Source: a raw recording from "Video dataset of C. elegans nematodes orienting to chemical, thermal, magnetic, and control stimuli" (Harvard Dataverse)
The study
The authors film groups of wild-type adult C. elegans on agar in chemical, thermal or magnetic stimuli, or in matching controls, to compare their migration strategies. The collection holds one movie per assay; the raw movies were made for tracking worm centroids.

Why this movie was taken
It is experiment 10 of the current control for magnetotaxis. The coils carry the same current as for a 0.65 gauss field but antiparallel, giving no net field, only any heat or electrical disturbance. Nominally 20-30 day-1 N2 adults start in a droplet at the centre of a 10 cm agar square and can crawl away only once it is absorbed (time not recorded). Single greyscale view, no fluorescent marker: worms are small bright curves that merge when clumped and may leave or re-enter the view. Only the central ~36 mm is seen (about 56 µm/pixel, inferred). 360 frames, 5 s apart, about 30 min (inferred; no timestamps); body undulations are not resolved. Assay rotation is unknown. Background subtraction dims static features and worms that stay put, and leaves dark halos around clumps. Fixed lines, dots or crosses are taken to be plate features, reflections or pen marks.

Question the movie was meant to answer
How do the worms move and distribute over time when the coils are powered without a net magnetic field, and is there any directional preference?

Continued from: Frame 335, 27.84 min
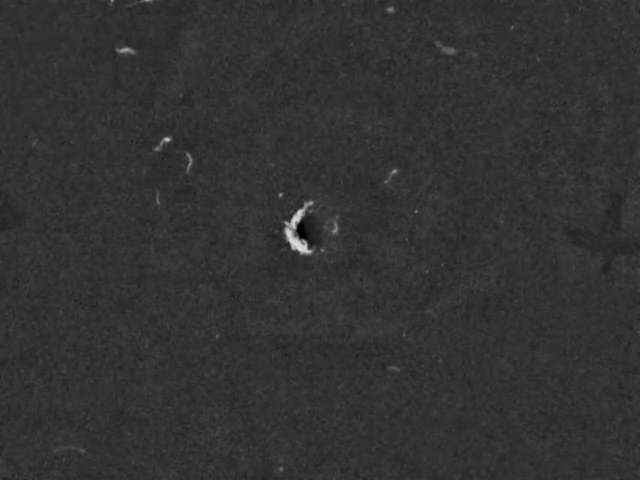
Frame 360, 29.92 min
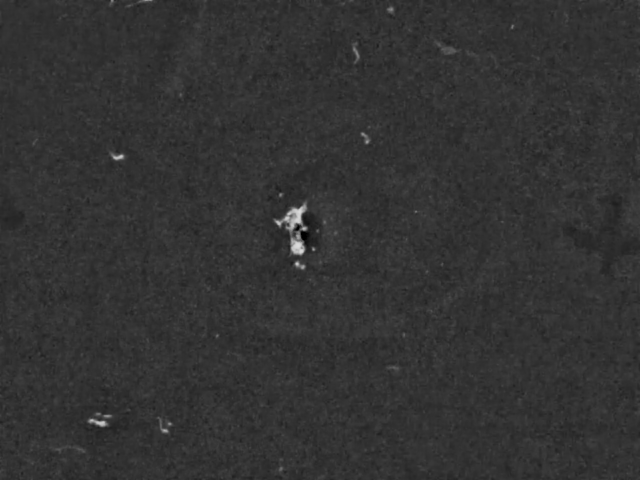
The recording ends with free worms still alternating runs and turns, and much of the group still at the release site. The worm that left toward the opposite side runs on along a curve at about 0.25–0.3 mm/s and is out of view by 29.0 min, the first to leave across that edge. A second follows nearly the same line from about 28.4 min, reaching about 14 mm out before turning back toward the centre between 29.25 and 29.59 min. A third from that flank advances at only about 0.1 mm/s. A shared exit or an agar track could explain this sequence.

The runner and the pair it crossed come within about 1.5 mm of one another at 28.17 min, then separate without clumping. Two, probably from this trio, enter the little-used half at 0.2–0.3 mm/s. One stalls from about 28.75 min, moves nearly 2 mm back toward the group, is compact near 29.25 min, then runs out again, as expected of a reversal and turn. The other reaches the far edge, drops out of view near 29.4 min and comes back in at once. A body detached from the mass at 29.59 min has most likely rejoined by 29.92 min.

The clump still branches and re-gathers, so weak residual liquid and looping returns probably both delay dispersal. Free worms now occupy both halves, which softens the bias stressed at 25.50 min without removing it: over the recording nearly nine in ten positions of worms more than 4 mm out lie in one half. With repeat visits and few leavers, the bias is visible here but cannot be assigned to any cue.

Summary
Crawling adults gradually left a confined group, and turns often brought them back. A worm crawls by bending its body against agar; search turns interrupt forward runs. The worms stayed in one active mass about 2 mm across for over 11 min, apart from one worm that left at 7.25 min, looped round the rim and rejoined by 8.0 min. Capillary forces from residual liquid probably held them, although no liquid was visible.

The first lasting departure came at 11.4 min, and others followed from 13.2 min. Free worms usually crawled at 0.15–0.3 mm/s, but many slowed, curled, doubled back or apparently rejoined. This resembles off-food local search. In other work that phase lasts about 15 min (PMC4358340), and only about half of individual worms show a clear switch (PMC12310198), so turning that persists to 29.92 min may be late local search or ordinary turning; time off food is unknown.

Exits spread to more flanks from about 14–16 min. At 25.50 min five worms were separate, and at 26.67 min the mass nearly split before re-merging. At 29.92 min much of the group remained at the release site, with several worms dispersed. Dispersal therefore reflected both slow release and looping paths.

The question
The movie answers this partly. It clearly shows how worms moved: delayed, staggered exit, then runs broken by turns and returns (11.42–16.59, 26.67–29.92 min). The distribution was one-sided. Nearly nine in ten positions of worms more than 4 mm out lay in one half of the arena, 16 of 17 tracked crossings of a 5 mm ring pointed there, and most lasting exits from view went over the same two adjacent edges. The exceptions were mostly loops (17.59, 21.92 min) and late runs: one worm left by the opposite edge by 29.0 min, and two entered the little-used half.

This is a bias in this recording, not evidence of a shared directional cue. The crossings are not independent: few worms left, some were counted repeatedly, early exits shared flanks, and headings within the favoured half ranged widely. Three other sham-current recordings showed weaker clustering of departures in other image directions, but assay rotation is unknown. Heat, electrical disturbance, plate asymmetry, where the liquid gave way and chance cannot be separated.

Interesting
1. Free worms apparently rejoined the mass (8.0, 14.50, 16.59, 22.67 min). Local search could loop them back, or worm odour or tracks could attract them. I am fairly sure of some returns, but not of attraction. Track individuals against simulated search paths, and test clean agar, worm-conditioned agar and *npr-1* mutants.

2. The mass became a branched, gapped structure, nearly split and re-merged (26.67–27.84 min). Thinning or patchy liquid could cause this, as could body contact. The shape change is clear; its cause is not. Image the liquid with dye at higher magnification and vary droplet volume.

3. Small spots appeared beside the mass during the recording, each where worm bodies had just been. One was there from 8.4 min until worms swept the place at about 14.2 min, another lay on the same side from about 18 to 27 min, and a third lay beyond the exit flank from 24.5 min to the end. They could be eggs, or debris moved by the worms. My confidence in eggs is low: one egg spans about a pixel, and worms tend to retain eggs without food (PMC12002139). Inspect the plates afterwards, or compare egg-laying-defective worms.

